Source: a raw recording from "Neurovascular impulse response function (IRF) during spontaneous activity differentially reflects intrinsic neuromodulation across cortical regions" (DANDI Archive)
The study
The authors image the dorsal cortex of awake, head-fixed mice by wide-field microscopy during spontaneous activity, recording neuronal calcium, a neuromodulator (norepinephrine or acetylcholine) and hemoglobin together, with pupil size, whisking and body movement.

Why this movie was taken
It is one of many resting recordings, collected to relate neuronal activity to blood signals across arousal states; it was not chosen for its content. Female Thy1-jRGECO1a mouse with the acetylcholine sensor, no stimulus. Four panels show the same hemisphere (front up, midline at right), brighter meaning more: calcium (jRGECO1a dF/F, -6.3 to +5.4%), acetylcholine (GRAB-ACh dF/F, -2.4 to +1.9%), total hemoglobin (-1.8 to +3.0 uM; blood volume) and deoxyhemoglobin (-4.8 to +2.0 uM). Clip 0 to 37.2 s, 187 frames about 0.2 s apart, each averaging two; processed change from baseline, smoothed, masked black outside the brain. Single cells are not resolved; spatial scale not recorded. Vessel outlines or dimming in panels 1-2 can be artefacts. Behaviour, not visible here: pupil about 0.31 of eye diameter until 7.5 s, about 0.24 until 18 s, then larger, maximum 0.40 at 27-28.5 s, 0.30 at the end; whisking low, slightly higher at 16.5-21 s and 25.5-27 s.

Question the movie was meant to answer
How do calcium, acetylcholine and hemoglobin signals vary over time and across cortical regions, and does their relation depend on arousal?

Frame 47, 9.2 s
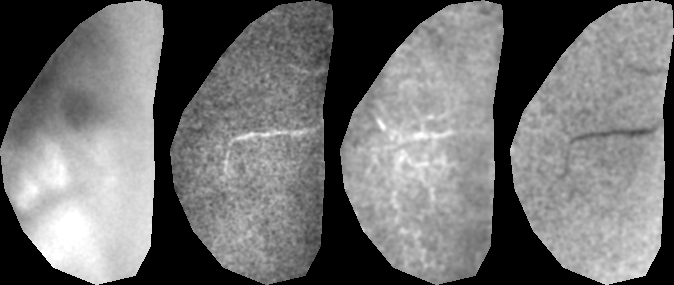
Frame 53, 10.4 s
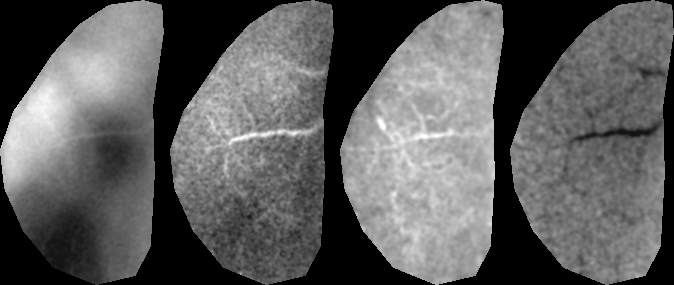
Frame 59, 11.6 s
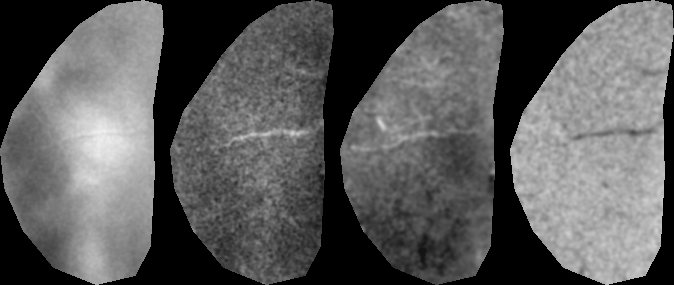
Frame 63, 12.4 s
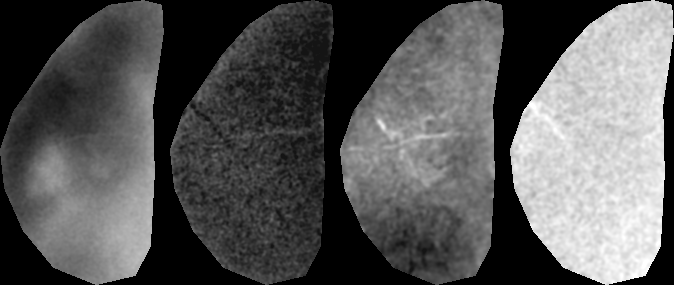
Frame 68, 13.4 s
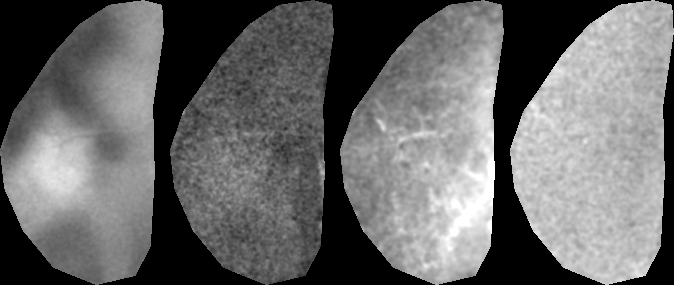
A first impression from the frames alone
The same posterior cortex turns bursts into very different vascular responses within about eight seconds. Posterior neurons burst very strongly at 9.2 s, and total hemoglobin there rises only moderately by 10.0-10.4 s, having begun before the burst. The burst at 12.6 s does not look larger, yet it is followed by the largest volume rise of the clip at 13.4-14.2 s, which starts from a clear local low (11.6-12.6 s). From 17.4 s the same neurons are active for over a second while volume falls. The notes treat each event separately and do not compare their gain. Inference: the response may depend on vessel state just beforehand. Arterioles that lost dilation during the 10.0-10.6 s pause may have more room to dilate, or the response may depend on vasomotion phase or on neuromodulator level (pupil small at 13 s, dilating at 18 s). A longer active period at 12.6-13.0 s is a plainer alternative.

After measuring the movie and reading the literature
Uneven blood responses, mostly explained by ordinary causes
In one recording, three bursts of activity at the back of a mouse's cortex were followed by different blood-volume changes, and most of the difference can be described by how long neurons were active plus brain-wide volume swings, although one clip cannot rule out a real change in how strongly vessels respond.

The first reader saw posterior cortex burst at about 9.2, 12.6 and 17.4 s with a different volume answer each time. The bursts and volume changes are real, in one movie. The contrast is smaller than described.

Event one is misleading when read from the burst frame. Volume had been rising since about 7.6 s over the whole hemisphere, and 70-80% of the posterior rise was over at 9.0 s, before the burst. Trough to peak, rises one and two are 2.67 and 2.99 uM postero-laterally, and 2.75 and 3.87 in mid posterior cortex. Medially the second is larger, and neurons were active for longer (4.06 against 2.23 %.s). Laterally an equal rise followed less measured calcium (0.63 against 1.79), which speaks against calcium alone. The low before event two is mapped by the neuronal pause at 10-11 s (r 0.85; 1.7% of windows do as well), so it may simply be the vessels' answer to silence.

The reader's refutation test was calcium through one kernel plus hemisphere-wide volume. It is met in part. Within 3-16.5 s, R2 is 0.87-0.88 and no circular shift of calcium does as well. Predicting one event from the other gives the right timing (r 0.96-0.98) but wrong amplitude: medially 2.33 against 3.54 uM, and 3.33 against 2.54 in reverse. Half-splits of all six movies give errors of similar size, so this is not evidence for a gain change, nor is it proof of a fixed gain. Over 20 bursts in six movies the residual does not follow prior volume (-0.17, within chance); a strong injected effect would have shown, a weak one would not.

Event three differs. Calcium was raised in 123 of 123 blocks, yet volume fell in 117 of 123 as the pupil widened. The dataset's abstract reports such a breakdown at high arousal and attributes it to norepinephrine. That cause is untested here, and the pattern is not general in these clips: volume fell at 2 of 5 bursts with a pupil rise, and pupil and volume correlate positively in the same mouse's other movie.

Could processing have made it? Two-frame averaging, smoothing and spatial blocks cannot make a volume rise start a second before a burst. Display clipping does distort both peaks' ratios; the 37-s excerpt, chosen for pupil variation, limits the statistics; wide-field mixing hides single arterioles.

Nearest print: linear superposition of ongoing and evoked volume (PMC3488699) and local plus pupil-linked global components (PMC4922613). Left as new: one awake, spontaneous example and an unproven medial mismatch.

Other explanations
1. Gain set by prior vessel state (about 8% as main cause). FOR: rise two is larger where the preceding level is lower (r -0.77; joint map fit R2 0.84); medial held-out underprediction. AGAINST: pre-level is part of the rise, so this correlation is built in; the low follows the calcium pause; the lateral low was deeper (-0.86 vs -0.62 uM), yet there the second response is overpredicted by the event-1 fit; pooled residual -0.17, inside the null.
2. Additive vasomotion phase. FOR: rise one precedes the burst and is hemisphere-wide. It is part of the best explanation, not a gain change; what drives the swing is untested.
3. Neuromodulator state for events 1 vs 2. Pupil fell at about 7.5 s, before both, so it does not separate them. Ca plus ACh also fits 3-16.5 s well (R2 0.84-0.87), so it is not excluded; the ACh panel may carry hemodynamic contamination.
4. Longer local activity alone. Supported medially, contradicted laterally (one burst clipped), and calcium-only fits are poorer.
5. Clipping, large vessel or motion. Clipping biases amplitudes; vessel exclusion leaves the effect. Motion was not measured.

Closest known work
PMC3488699 (Saka 2012; opened, passages), nearest: evoked HbT response size depends on phase and size of ongoing fluctuations by linear superposition. Same: burst on a rising or low phase gives a different volume change. Differs: anesthetized rodents, whisker stimulation. What is left as new: only a spontaneous, awake example with calcium imaged, and an unproven medial gain mismatch.
PMC4922613 (opened, passages): awake mouse visual cortex, local plus global hemodynamics, global correlates with pupil; no calcium, stimulus-driven.
Dandiset 001211 record (opened): IRF breakdown at high arousal, same data set.
PMC7758068 (abstract only): arousal state changes blood volume and coupling.
PMC11177117 (opened, passages): imaging system for the same sensors; no burst comparison in the passages read.

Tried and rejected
Free-form FIR kernel: right order of peaks (0.38 vs 0.84 medial) but about a third of the amplitude and unstable across windows. Rectified calcium: better before 16.5 s (R2 0.61, 0.75), overpredicts event 3. Pupil as additive regressor: weaker than anterior HbT before 16.5 s. Simple -0.68 correlation of HbT change with pre-burst HbT: not used, regression to the mean. Pupil-linked volume fall as a general rule: not supported, 2 of 5 bursts. In 989 and 009 the fitted local gain is negative in some splits, so those two movies are weak tests.

